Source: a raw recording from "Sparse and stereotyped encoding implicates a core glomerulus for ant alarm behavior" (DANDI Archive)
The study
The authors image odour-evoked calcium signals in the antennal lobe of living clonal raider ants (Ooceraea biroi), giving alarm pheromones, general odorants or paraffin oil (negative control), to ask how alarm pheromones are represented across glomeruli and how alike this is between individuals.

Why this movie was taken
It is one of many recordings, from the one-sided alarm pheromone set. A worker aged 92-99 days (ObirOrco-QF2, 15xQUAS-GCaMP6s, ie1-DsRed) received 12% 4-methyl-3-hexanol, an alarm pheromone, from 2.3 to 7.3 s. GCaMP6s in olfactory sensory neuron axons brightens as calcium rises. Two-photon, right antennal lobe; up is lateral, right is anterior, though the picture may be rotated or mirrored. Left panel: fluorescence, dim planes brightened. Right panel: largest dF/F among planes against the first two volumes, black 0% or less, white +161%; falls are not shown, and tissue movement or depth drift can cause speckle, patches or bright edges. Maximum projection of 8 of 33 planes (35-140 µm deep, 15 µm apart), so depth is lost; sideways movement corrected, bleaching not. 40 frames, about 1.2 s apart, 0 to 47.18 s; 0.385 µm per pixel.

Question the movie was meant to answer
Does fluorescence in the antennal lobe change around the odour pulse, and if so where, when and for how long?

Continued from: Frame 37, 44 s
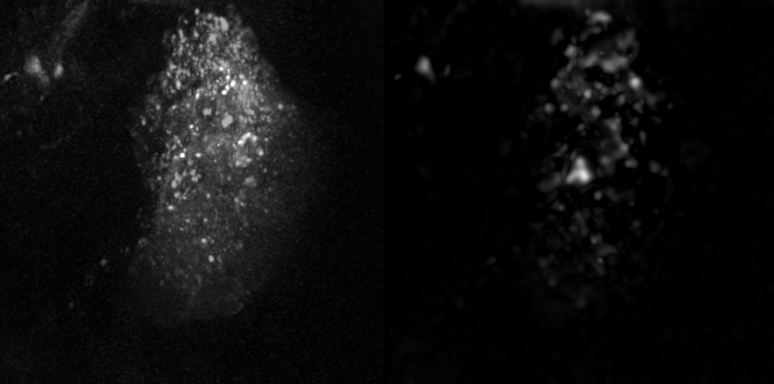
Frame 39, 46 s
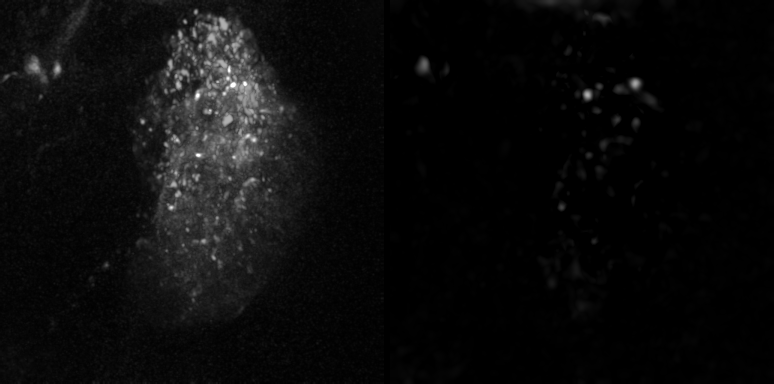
The antennal lobe has probably swung back close to its baseline depth nearly 39 s after the odour ended, leaving most sensory terminals without a detectable calcium rise. The displaced pattern largely holds at 45 s, though speckle in the medial half thins. By 46 s the three-lobed posterior domain, the lateral-tip arc and the anterior middle patch vanish together, while raw fluorescence loses a cluster of compartments near the posterior domain. Terminals with different inputs would probably not all lose their calcium within one volume, so this is better explained by movement.

The compact posterior-lateral spot rebrightens at 45 s while the posterior domain is still bright, so the opposition I described at 44 s is not consistent; independent activity in a few terminals becomes somewhat more plausible, though local drift could also restore its focus. The anterior spot persists but is well below its strength at 25 to 29 s, and its tail nearly disappears at 45 s and returns at 46 s, so the tail tracks movement better than sustained calcium.

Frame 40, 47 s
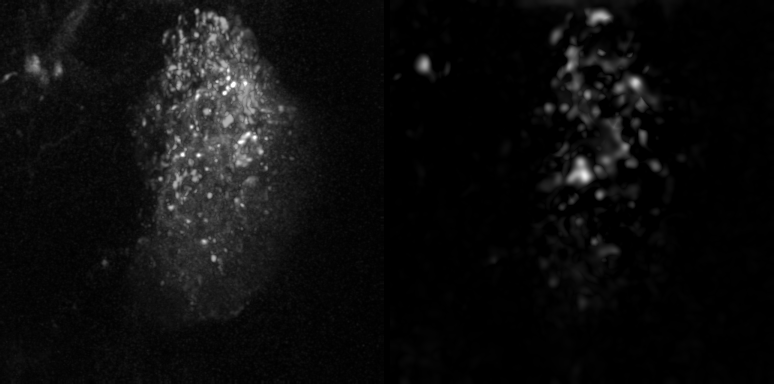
The antennal lobe has probably been displaced through the focal planes once more, nearly 40 s after the odour ended. Within one volume the three-lobed posterior domain, the lateral-tip arc and the anterior middle patch return with their familiar outlines, while many small spots appear and raw fluorescence swaps its set of intense spots. A burst of receptor input could brighten many terminals, but so late and so exact a repeat favours movement.

The compact posterior-lateral spot dims in place, as at 41 and 44 s, which suggests a small change in focus. Its raw brightness has nevertheless survived every swing since 33 s, so a slow, spontaneous calcium rise remains possible. The anterior spot brightens with the displacement, so position explains at least part of its signal.

Over the whole movie, sensory axons give a sparse response rather than a widespread one. Terminals at the anterior edge of the lateral half, in a ring farther medially on the anterior side and at the medial end begin to brighten together at 7 s. The medial patch clears first, then the anterior domain, while the ring's site fades last; movement blurs how long each signal truly lasts.

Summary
The antennal lobe receives olfactory sensory axons, which in insects generally sort by receptor into glomeruli. When odour excites them, calcium enters their terminals and GCaMP6s brightens.

At 0 s the terminals were near baseline. The pulse (2.3 to 7.3 s) brought no lobe-wide rise. At 7 s, three compact sites began to brighten together: a two-part domain at the anterior edge of the lateral half, a ring farther medially on the anterior side, and a patch at the medial end. They grew to 10 s, with raw fluorescence rising too. At 12 s many other sites brightened within one volume, together with bodies outside the lobe, probably because the brain shifted in depth.

From then on the lobe seemed to rock between focal positions. The lateral-tip arc and three-lobed posterior domain, prominent at 13 and 28 s, were nearly absent at 34 and 38 s and back at 47 s with familiar outlines. Meanwhile the responding sites faded: the medial patch by about 21 s, the anterior domain by 35 s.

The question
Yes, fluorescence changes in a few places, most convincingly at these three sites, probably one or a few glomeruli each. The anterior domain was near baseline at 6 s, about 55% in its brighter part at 7 s, 135% at 10 s and 150% at 12 s, back to half by about 24 s and close to baseline by 35 s. The ring reached about 80% at 11 s and its site faded most slowly; the medial patch reached about 50% at 8 s. A second trial of this odour in the same ant shows the same sites, timing and order of fading. The start, nearly 5 s after the valve signal, probably includes delivery delay. So sparse a response matches other work on alarm pheromones in this species (PMC11265976). The central spot (4 to 12 s) starts too early and repeats only weakly. The broad pattern at 12 to 13 s is probably displacement. Near-baseline volumes at 34, 38, 42 and 46 s argue against a widespread lasting rise. Movement and uncorrected bleaching make the durations approximate, no paraffin-oil trial was compared, and responses in planes not shown could be missed.

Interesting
1. The three sites appear to clear at different rates: the medial patch in several seconds, the anterior domain with a half-time near 8 s, the ring more slowly. Receptors might differ in how long they stay active, or odour might linger. Confidence is moderate, because drift reshapes the ring. Depth-registered single-plane traces over repeated trials would test it. In one trial with 4-methyl-3-heptanol, this ant's medial patch and, weakly, its ring rose but the anterior domain did not, so the sites may separate the two alcohols.

2. The lobe seems to switch repeatedly between a few positions, especially from 36 to 47 s. Muscle contraction or haemolymph pumping could drive this. I am fairly confident of the movement, not its cause. Filming the body while imaging a calcium-insensitive label in all 33 planes would test it, and air-only trials would show whether odour matters.

3. A compact posterior-lateral spot climbs from 30 to 33 s and then stays bright in raw fluorescence through every swing. It could be spontaneous calcium in a small glomerulus or axon bundle, or a structure drifting into view. Confidence in activity is low. The spot beside the anterior domain is weaker evidence, since it dims and recovers with position. Longer no-odour recordings with a calcium-insensitive reference would separate these.

